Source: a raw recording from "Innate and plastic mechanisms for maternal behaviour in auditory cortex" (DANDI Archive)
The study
The authors image calcium in excitatory or inhibitory neurons of the auditory cortex of female mice while playing tones, recorded pup distress calls and calls morphed in tempo. They ask how much of the cortex's sensitivity to pup calls is innate, and how experience with pups and oxytocin shape it.

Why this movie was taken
It is one of many recordings made to follow mice across stages of co-housing. NV54 is a C57BL/6 virgin female housed with a mother and litter, tested for retrieval every 12 hours and imaged here when she had just begun to retrieve pups. Prototypical calls (most common interval between syllables) and non-prototypical calls were played; the session name lists j8a (prototypical), j1a and j3a (non-prototypical). Sound times are not stored. One grey two-photon panel shows a calcium indicator (not named) in excitatory neurons; a cell brightens as calcium rises with firing. The 59.14 s clip (232 frames, about 3.9 per second) comes from raw frames 756-989 of 1220. A 3-frame (0.8 s) running mean blurs fast changes. Contrast is fixed; motion and bleaching are uncorrected. Scale is not recorded; the picture may be rotated or mirrored.

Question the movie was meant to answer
Do excitatory neurons in auditory cortex respond to prototypical and non-prototypical pup calls at this stage, and if so which ones?

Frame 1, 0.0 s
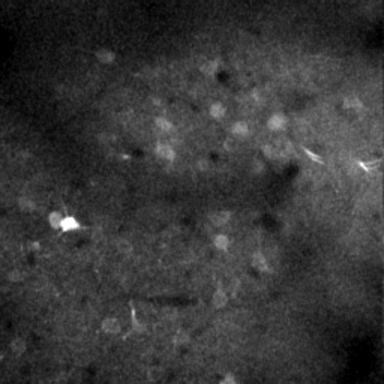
This is a patch of auditory cortex in a female mouse that has just begun retrieving pups, with excitatory neurons carrying a calcium indicator. Sound reaches these cells through the thalamus and local recurrent synapses. When a neuron spikes, voltage-gated channels let calcium in, and the indicator brightens within a fraction of a second, then decays more slowly as the calcium is cleared. Inhibitory neurons, unlabelled here, normally keep such responses brief and sparse. The calls probe whether the cells fire to prototypical pup-call tempo alone or also to slower or faster versions.

At the start most of the population looks quiet: a few dozen somata stand only modestly above the neuropil, the felt of fine dendrites and axons between them. A few show a darker centre, as expected where indicator is kept out of the nucleus, while others look evenly filled. Blood vessels, which lack indicator, probably make the dark spots and bands. One soma is saturated and its proximal dendrites are visible, beside a much dimmer neighbour; short bright processes lie elsewhere. One frame cannot separate firing from heavy expression or poor health in that cell, so only changes over time will identify responders.

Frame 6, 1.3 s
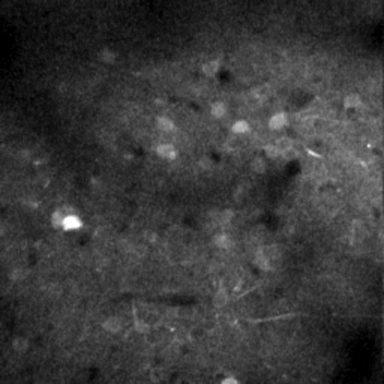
One excitatory neuron probably begins to fire at the end of this interval. Its soma, in the group above the large dark band, brightens sharply between 1.0 and 1.3 s while adjacent somata stay nearly steady. A jump confined to one cell fits a burst of spikes letting in calcium, but the cell had dimmed slightly earlier, so it remains a candidate until a decay is seen. Without sound times, it cannot be tied to a call.

Most other changes probably come from the cortex shifting in depth under the objective. From about 0.3 s, the saturated neuron loses its visible dendrites and rounds up, the bright processes at the far side fade, and long, thin neurites gradually appear among the lower cells. Calcium entry could light up a neurite, but so many structures swapping together favours a new optical slice. The lower soma that dims and blurs therefore need not have gone quiet.

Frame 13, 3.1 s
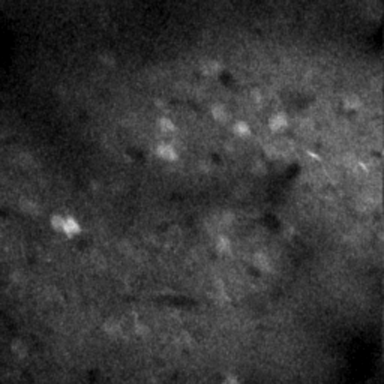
The candidate neuron above the dark band probably completes a calcium transient. Its soma keeps brightening to a peak around 1.8-2.0 s, then dims by 2.6 s and further by 3.1 s, while the soma beside it changes much less. That rise and slower fall fits a short burst of spikes followed by calcium clearance, which strengthens the earlier reading. Tissue movement may exaggerate the last part of the fall, and the call, if any, that drove it is unknown.

From about 2.6 s the cortex probably shifts in depth again: the long neurites among the lower cells fade almost completely, the very bright neuron loses its saturated core and changes outline, and the two stacked somata brighten together. Those two could be firing, but their change coincides with the shift, so I would not count them. A small soma below the dark band also brightens near 1.8 s and fades, but the same movement could explain it.

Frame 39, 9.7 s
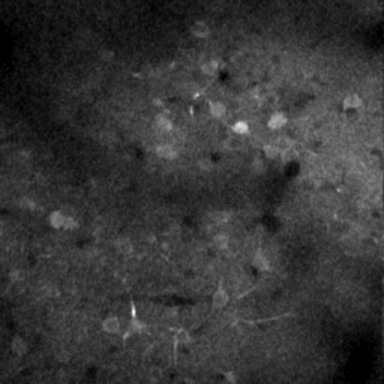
The candidate neuron above the dark band fires again, which makes its first transient more secure. Its soma, still above its starting level, climbs once more between 3.6 and 4.6 s, eases by 6 s, then rises from 6.4 s and stays bright to 9.7 s, while the larger soma beside it barely changes. Repeated rises in one cell fit successive bursts, each letting in calcium before the last load is fully cleared.

A small neuron below the dark band probably fires at the end of this interval. Its upright dendrite lights up strongly from about 9.2 s, its soma brightens more modestly and shorter dendrites appear, while the soma beside it hardly changes. Spikes spreading back into dendrites could raise calcium this way. A nearby cell, long neurites and processes above the band appear at the same time. The tissue moves only slightly near 9.0 s and steady cells look as they did before, so a synchronous input, perhaps a sound, is somewhat likelier than another depth shift.

The initially saturated neuron fades to roughly its neighbour's level by 7.4 s and stays low. Calcium clearance after strong firing fits better than fixed heavy expression, though its partial rebound at 6.4 s points to some movement.

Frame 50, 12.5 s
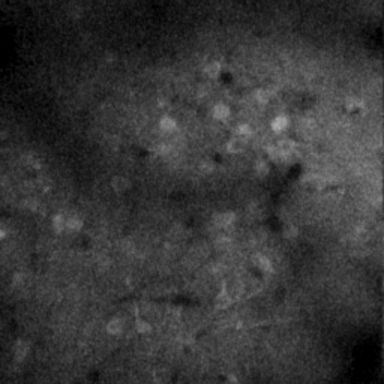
No excitatory neuron shows a strong new onset of firing here; two that were active are probably clearing calcium. The small brightest soma above the dark band loses about half its extra brightness between 9.7 and 12.0 s, while the larger soma beside it stays bright. A smooth loss in one cell fits clearance after its repeated bursts.

The small neuron below the band peaks near 10.2 s, then its soma and upright dendrite dim over about two seconds while the ring-shaped soma beside it holds steady. Bright processes above the band fade in step. The tissue hardly moves between 9.5 and 12.0 s and steady cells stay as sharp as before, so this joint decline fits calcium clearance after a shared burst better than a change of depth, and it strengthens the firing call. The soma's change from star-shaped to round then reflects its dendrites dimming. A faint ring-shaped soma left of the band brightens briefly near 11.5 s as the topmost soma fades, too weakly to call.

Between 12.0 and 12.5 s the tissue shifts sideways and probably in depth, so the evened-out pair at the far side is not evidence of firing.

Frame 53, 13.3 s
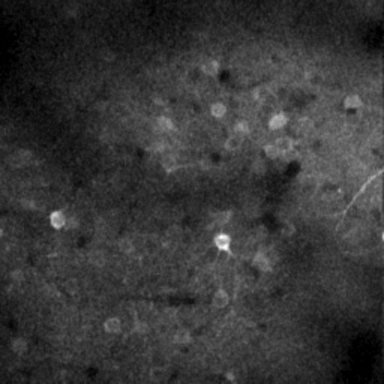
Two excitatory neurons probably fire almost together here. Below the dark band, a barely visible soma emerges by 13.1 s and nears saturation by 13.3 s, lighting its rim and proximal dendrites around a darker, probably nuclear, centre. Across the tissue, one cell of the evened-out pair, the one that began as the dim neighbour of the saturated neuron, brightens steeply while the other dims slightly. Spikes admitting calcium could do this, and a shared synaptic input, possibly a call, could recruit both.

The cortex is also swinging back from its movement at 12.5 s: a long neurite and a process near the band appear, the lower neurites fade, and several somata sharpen into rings without brightening much. But it returns to much the view it had before that movement, when the first cell was almost invisible and the second clearly dimmer. That favours calcium entry over labelled cells entering the slice; a decay while the slice stays stable would settle it.

The initially saturated neuron stays dim as the view recovers, so calcium clearance remains a better account of its fading than fixed heavy expression.

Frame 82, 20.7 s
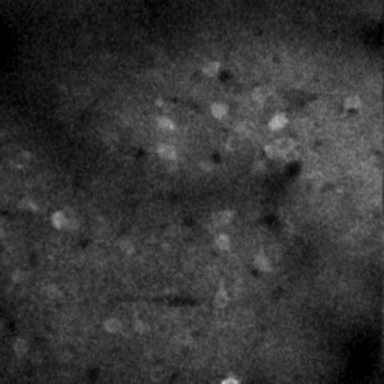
The excitatory neuron below the dark band probably did fire near 13.3 s and has since been clearing its calcium. Its soma and proximal dendrites dim steadily, mostly by 16.9 s, then more slowly to near its neighbours' level. At 18.2 s the surrounding cells and the curved process above the band look much as they did at 13.3 s, yet this soma is far dimmer. That makes calcium decay likelier than the depth shift I feared. The brighter cell of the far-side pair also dims early, so shared firing is plausible, though less secure.

The lower stacked soma probably fires next: it brightens between 15.9 and 16.9 s, stays bright through 19.5 s, then begins to fade. Its brightness at 18.2 s, against its faintness at 13.3 s, favours calcium entry.

Neurites come and go from 15.9 to 18.2 s, through activity or small depth changes. A soma at the lower edge brightens strongly by 20.7 s, a new candidate awaiting decay. None can be tied to a call.

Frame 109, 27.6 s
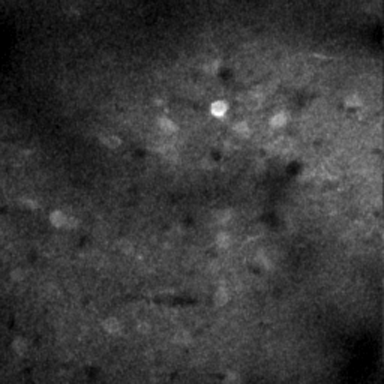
Excitatory neurons fire here both together and alone. Near 22-23 s three cells brighten within about a second while the tissue is still. Above the dark band, the same soma that fired in the first seconds rises sharply from 22.0 to 22.8 s, then loses most of that signal by 24.1 s, as expected for a short burst followed by calcium clearance. Below the band, a small two-lobed cell that also lit up near 1.8 and 18.2 s peaks at 23.0 s and fades. The lower-edge candidate dims to 21.6 s, rises again to about 22.5 s, then decays until it is faint. A shared input, possibly a call, could recruit all three, but chance could too.

The neuron just above the first one then fires without them. It begins to brighten at 26.6 s and nears saturation by 27.4 s, with a bright rim around a slightly darker, probably nuclear, centre. The rise comes before the tissue slides at 27.6 s, when a ring-shaped soma appears left of the band and the paired rings blur, so movement did not cause it. Beaded neurites below the band flash near 26.9 s, also before the slide, which favours activity. None of this can be matched to calls.

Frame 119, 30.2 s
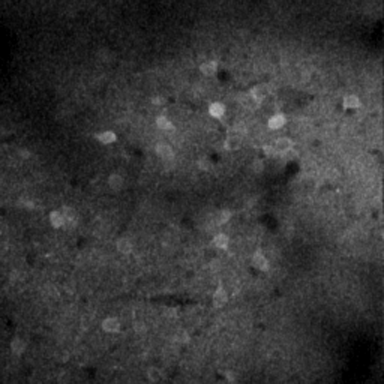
The neuron above the dark band that neared saturation at 27.4 s completes a calcium transient. Its soma stays bright through 28.2 s, has lost about half its extra signal by 29.2 s, then falls only slowly, still above most neighbours at 30.2 s, as expected if spiking stopped and calcium was being cleared. Neighbouring somata sharpen during the fall, so general blurring cannot explain it.

Two newcomers left of the band are probably active as well. A ring-shaped soma, invisible before 27.4 s, appears as the tissue moves, stays after it has settled back, fills in and shows a tapered process. A fainter round cell below it appears by 28.2 s, peaks at 28.7 s and has lost over a third of its signal by 30.2 s. The steady somata again look as they did before the movement, so a lasting change of depth is a weaker explanation than calcium entry, although the shared onset with movement leaves some doubt. Near the bright neuron, the cell that fired at 22.8 s fades and a thin ring with a dark, probably nuclear, centre shows briefly, which could be weak activity or a small tilt of the slice. No call can be assigned.

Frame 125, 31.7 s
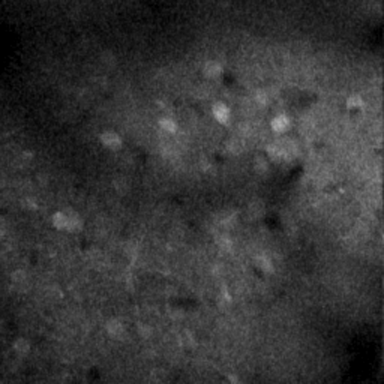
The soma left of the dark band probably fires a little more before the cortex moves. It brightens further between 30.0 and 30.7 s while the tissue is still and the cells above the band hold nearly steady, so calcium entry in that one neuron fits; the two brightest somata show no fresh burst.

Between 31.0 and 31.2 s the tissue slides and changes depth, and somata across both sides of the band blur or dim together. The paired rings lose their dark, probably nuclear, centres and merge into a diffuse patch, as expected when the slice leaves the level of the nuclei. The dark round spot beside them, probably a vessel, stretches into an oblique streak, which calcium cannot explain.

The soma left of the band loses much of its brightness across this shift, so its fading cannot yet be read as calcium clearance. Long, thin neurites emerge among the lower cells by 31.5-31.7 s as nearby somata fade, which shows that movement alone can bring neurites into view. That does not account for neurites that flashed while the tissue was still. Brain movement from the animal's own activity is a possible cause, but her behaviour is not visible.

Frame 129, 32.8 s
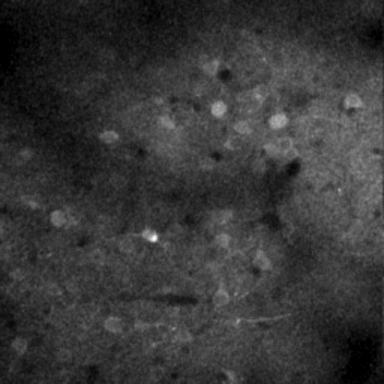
The small cell below the dark band probably fires, this time more strongly than before. It is absent at 31.7 s, emerges by 32.0 s and is nearly level by 32.5 s with a thin process; the running mean could stretch an abrupt step into such a ramp. The same two-lobed cell, with the brighter spot at the same end, lit up and faded near 1.8, 18.2 and 23.0 s. Repeated rises from near invisibility fit spikes admitting calcium and argue against a permanently filled or unhealthy cell. The compact bright spot may be a thick process leaving the soma.

The cortex is meanwhile settling back toward its earlier depth. Over the same second, the paired somata regain dark, probably nuclear, centres, the upright lower neurites vanish, and horizontal beaded ones, probably axons or thin dendrites, appear. The dark vessel-like streak below also lengthens. Movement therefore coincides with the onset, but the view at 32.8 s resembles that at 30-31 s, when this cell could not be seen. The two brightest somata above the band show no fresh burst, so no shared response to a call is evident. A decay while the neighbours stay sharp would support firing.

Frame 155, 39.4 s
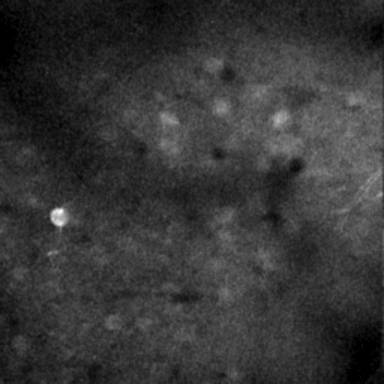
An excitatory neuron across the tissue, opposite the paired rings, probably begins firing at the end of this interval. It is the dim neighbour of the initially saturated neuron, the cell that brightened at 13.3 s. Its soma stays modest through 38.7 s, then nears saturation by 39.4 s with a thin dendrite in view. It was already visible at that place and size, so a new cell entering the slice is unlikely, although most other somata blur then; decay is needed.

The lower stacked soma is bright by 33.8 s while its surroundings look unchanged, holds to 37.1 s and then fades. Repeated spiking followed by calcium clearance would explain this, as in its earlier episode.

The small cell below the band dims sharply by 35.1 s while a nearby horizontal neurite persists, which supports firing. It partly rebounds at 36.1 s, through a second burst or the small movement near 34.8 s, and is nearly gone by 38.4 s. The soma left of the band fades gradually after the tissue has settled, as clearance would. Several short neurites below the band brighten together from about 36.2 s, peak at 37 s and fade by 38.5 s while the tissue is still. That favours calcium in dendrites or axons, though their parent cells cannot be traced. No change can be assigned to a call.

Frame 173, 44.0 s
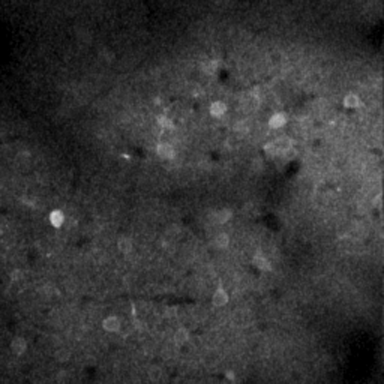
The neuron opposite the paired rings probably did fire: its soma stays near saturation from 40.2 to 41.7 s, with its thin dendrite still in view, then dims gradually through 44.0 s while remaining the brightest cell. Sustained spiking followed by calcium clearance fits this. Many other somata are sharper at 43.3-44.0 s than at 39.4 s, so general blurring cannot explain the fall. Its dendrite disappears as it dims, as expected if dendritic calcium falls too.

The tissue settles back after its movement near 39.7 s. The neurites at the opposite side fade by 42.5 s, while a pear-shaped soma below the dark band, probably pyramidal, sharpens to show its tapering dendrite without brightening much.

Between 43.0 and 44.0 s several structures brighten together while the tissue is still: the lower stacked soma, a compact bright process beside it, and the upright dendrite of the small neuron that fired near 10 s. Steady somata do not change with them, so near-synchronous activity is likelier than another depth shift, and the stacked soma's earlier firing episodes gain support. A shared input, possibly a call, could be responsible. The two bright somata above the band show no clear burst, and no call can be assigned.

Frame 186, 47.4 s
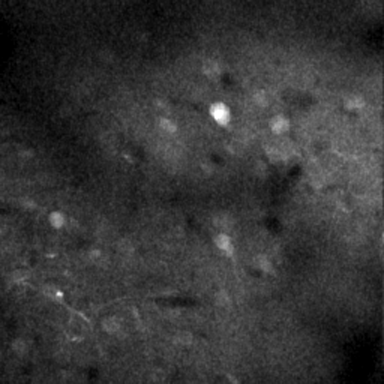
Two excitatory neurons fire in turn here, the clearest activity so far, and both have fired before. Between 44.0 and 44.5 s, one of the two bright somata above the dark band, the neuron that fired at 27.4 s, jumps to near saturation, lighting its rim and a dendrite, while its neighbours and the paired rings hold steady and sharp. A depth shift would not single out one cell, so a strong burst of spikes is likely. Its darker, probably nuclear, centre fills by 45.1 s, through slower calcium spread into the nucleus or simple saturation. It stays saturated to 46.6 s. Its earlier transient lost half its signal in under two seconds, so continued spiking is likelier than slow clearance alone.

Below the band, the ring-shaped soma that fired at 13.3 s flares between 45.6 and 46.3 s with several dendrites, then begins to dim by 46.9 s while the pear-shaped cell nearby stays sharp, so calcium clearance fits. The lag of more than a second argues against one brief shared response, though a call could have driven either.

By 47.4 s the tissue shifts: rings blur and neurites appear at the opposite side, so the upper neuron's fall is not yet a secure decay.

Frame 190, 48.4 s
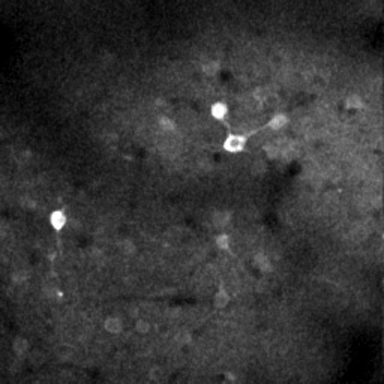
Two excitatory neurons probably start firing almost together. Between the two bright somata above the dark band, a cell indistinguishable at 47.4 s appears by 47.6 s and nears saturation by 48.1 s, around a darker, probably nuclear, centre. The neuron opposite the paired rings, which fired at 39.4 s, follows roughly one frame later, lighting up with a descending dendrite by 48.1 s. The running mean could stretch abrupt bursts into these ramps. The near-synchrony fits a shared input, possibly a call, but movement contributes: the tissue makes one of its largest shifts near 47.6 s, and the long lower neurites fade as ring-shaped somata nearby sharpen. Because other somata brighten little, calcium entry is still likelier; decay at a stable depth would test it.

Dendrites of the new cell run toward both neighbours, but meeting in this slice does not show a synapse, and the pale right-hand neighbour does not brighten strongly.

The upper neuron regains an even, saturated fill, so its earlier dimming was probably movement, not calcium clearance.

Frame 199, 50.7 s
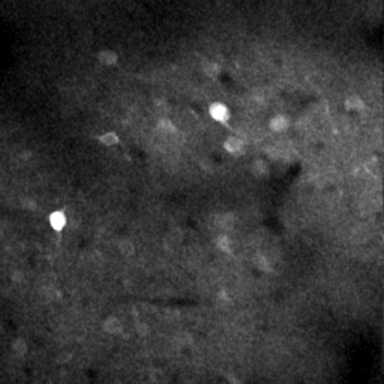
The neuron between the two bright somata above the dark band has probably stopped its burst and is clearing calcium. Its soma dims steadily from 48.6 to 50.2 s, losing almost half its extra signal, while keeping its ring shape and dark, probably nuclear, centre, and most neighbours change little. That decay in a nearly stable slice strengthens the firing call. Its process toward the pale right-hand neighbour fades with it, as expected if it belongs to this cell. The process at the upper neuron instead thickens, so it probably belongs at least partly to that neuron, correcting my earlier assignment.

The neuron opposite the paired rings stays saturated, so the two cells shared an onset but not a time course; continued spiking or saturation could explain this.

Between 50.2 and 50.7 s the tissue moves again, the pear-shaped cell and lower rings blur, and two somata appear at the far left of the upper group. One is the soma left of the band that brightened from 27.6 s, in the same place and shape; the other began to rise by 49.9 s, before the movement. Both are therefore plausible new firing, pending decay. The upper neuron's slight enlargement is ambiguous.

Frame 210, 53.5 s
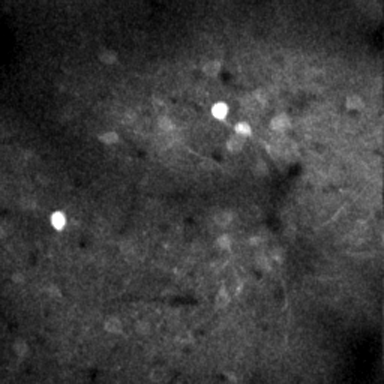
An excitatory neuron between the saturated upper neuron and the ring-shaped cell beside it very probably fires again. It is the small soma that fired in the first seconds and at 22.8 s. Undetectable at 52.5 s, it is moderate by 53.0 s and near saturation by 53.5 s, a rise that spikes admitting calcium would produce. The cortex moves over the same second: the ring-shaped cell blurs, the pear-shaped neuron below the band loses its crisp outline, and long neurites appear on both sides. A strongly labelled cell merely entering the slice is unlikely, because this soma has been faint at the same place in sharp views between its earlier episodes. It sits where the upper neuron's process ended, so that process may belong to either cell, making my last assignment less secure.

The two somata at the far left of the upper group dim gradually after the tissue settles, as calcium clearance would. The pear-shaped neuron's outline and upright dendrite sharpen at 52.2-52.5 s with only modest brightening, so movement may explain that.

The upper neuron and the one opposite the paired rings stay saturated, which fits continued firing or slow clearance, but saturation would hide partial decay. No call can be assigned.

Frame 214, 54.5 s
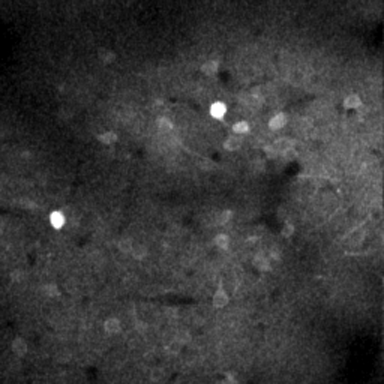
The excitatory neuron beside the saturated upper cell probably stops its burst and begins clearing calcium. Its soma loses its near-saturated patch and dims modestly from 53.8 to 54.5 s, while several neighbours sharpen. That fits decay and slightly strengthens the firing call, but its outline also flattens, so a different slice through the cell could account for part of the loss. The process between them widens into the upper neuron's soma and persists as the other cell dims, so it more likely belongs to the upper neuron.

The cortex is shifting in depth again. Short neurites above the pear-shaped neuron are bright at 53.8–54.0 s, then fade as that cell regains its crisp rim and upright dendrite. A horizontal neurite appears beside the dark band from 54.3 s. The pale right-hand soma becomes more compact without a strong rise, so I would not count it as firing. The two saturated neurons stay bright, and no call can be assigned.

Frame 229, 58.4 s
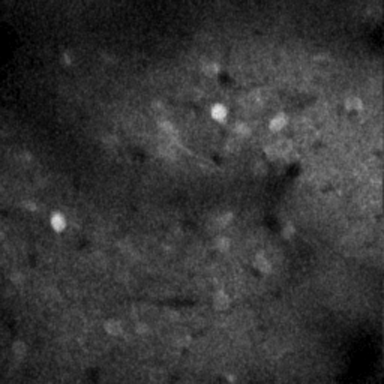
The two long-saturated excitatory neurons, the upper one above the dark band and the one opposite the paired rings, are probably clearing calcium after their prolonged firing. Both somata start to lose saturation around 55.8-56.3 s and dim gradually to 58.4 s, keeping similar size and still outshining their neighbours. The pale right-hand neuron holds nearly steady, and at 57.9 s the pear-shaped cell and paired rings are still recognisable, so bleaching or general blurring is unlikely to explain the whole fall. This decay strengthens both firing calls. Their parallel decline could reflect loss of a shared drive, but saturation hides when spiking stopped.

The neuron beside the upper cell also dims, becoming faint by 58.4 s. Its earlier decline fits clearance, but the final drop coincides with blurring of other somata.

The soma emerging around 56.3 s beside the long curved process is the lower stacked cell, brightening as it did near 17, 34 and 44 s, and it then fades slowly. A small movement accompanies it, but its record makes renewed firing plausible. Neurites at 55.3-55.8 s, beaded processes near the pear-shaped cell at 57.1 s and the curved process at 57.9 s come and go, through activity or small depth changes. No call can be assigned.

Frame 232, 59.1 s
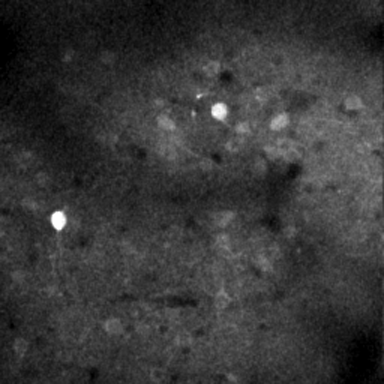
The excitatory neuron opposite the paired rings probably fires again just as the clip ends. Its soma climbs back to saturation between 58.4 and 58.9 s and its descending dendrite reappears, as it did at the 48.1 s onset; renewed spikes admitting calcium would do this. The cortex also returns toward a sharper depth, however: the pear-shaped neuron below the band regains its rim and upright dendrite, and the long curved process fades. But the soma ends far brighter than at 57.9 s, before the blur, so movement alone probably does not explain its rise. The upper neuron recovers more modestly, around a slightly darker, probably nuclear, centre. Its partial recovery does suggest that depth change contributed to the last part of the earlier fall in both cells.

Two small bright processes beside the upper neuron emerge from 58.6 s, where they also flashed near 9.7, 36 and 44.5 s, mostly while the tissue was still, so activity is likelier than a new slice. Across the clip, activity looks sparse and mostly staggered, with a small set of neurons firing repeatedly, but without sound times it cannot show which calls, if any, drive these cells.

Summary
Excitatory neurons in this auditory cortex receive sound through the thalamus and local synapses. Spikes admit calcium, the indicator brightens, and clearance dims it. Activity was sparse and mostly staggered, and came from a small set of neurons firing repeatedly. A small soma above the dark band fired near 1.8 and 4.6 s, stayed active to about 9 s, and fired again at 22.8 and 53.5 s. The upper neuron beside it fired at 27.4 s and far more strongly from 44.5 s. The neuron below the band fired at 13.3 and 46 s. A small two-lobed cell below the band lit up near 1.8, 18 and 23 s and most strongly from 32 s. The far neuron opposite the paired rings, first seen as the dim neighbour of the saturated cell, brightened at 13.3, 39.4, 48.1 and 58.6 s. A ring-shaped cell beside the upper neuron fired once strongly, at 48.1 s.

The cortex also moved every few seconds. These movements blurred cells and swapped some neurites, but the view returned to much the same slice within a second or two, so changes that outlasted a movement are mostly calcium.

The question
This movie does not answer it. Without sound times, no transient can be assigned to prototypical call j8a, to non-prototypical j1a or j3a, or to spontaneous activity. It does show which cells were active: most securely the upper, small, ring-shaped, below-band and far neurons, each with a rise and decay that movement does not explain. The same five also brightened and dimmed in another recording of this field at this stage, when only prototypical calls were played. That confirms they are active cells, but again without sound times it does not show tuning. The two-lobed cell, the lower stacked soma and the soma left of the band are probable. Many somata show no clear transient, but silence to these calls cannot be claimed. Motion correction and stimulus timestamps would be needed.

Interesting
1. The upper neuron lost half its extra signal in about 2 s after 27.4 s, yet stayed mostly saturated for some 11 s after 44.5 s. The far neuron likewise stayed bright from 48 to 56 s, while the ring-shaped cell halved within about 2 s. Since the upper neuron can decay quickly, prolonged spiking is likelier than sluggish clearance, although saturation hides part of the time course. Confidence is moderate. Targeted electrophysiology with unsaturated imaging would test it.

2. Cells sometimes started together: the below-band and far neurons near 13 s, three cells at 22-23 s, and the ring-shaped and far neurons near 48 s. Shared auditory input, arousal or chance could explain this. About half of onsets fell within 0.8 s of a movement, close to what chance predicts, so movement does not account for most of them. Confidence in a shared drive is low. Repeated call trials with faster imaging, pupil tracking and movement tracking would separate these.

3. The initially saturated neuron dimmed by 7.4 s and stayed low even when its neighbour was bright. In the other recording of this field it was mostly dim and brightened again at the end. Ended intense firing therefore fits better than fixed heavy expression, with moderate confidence. A calcium-insensitive red marker and repeated imaging would check this and the cell's health.

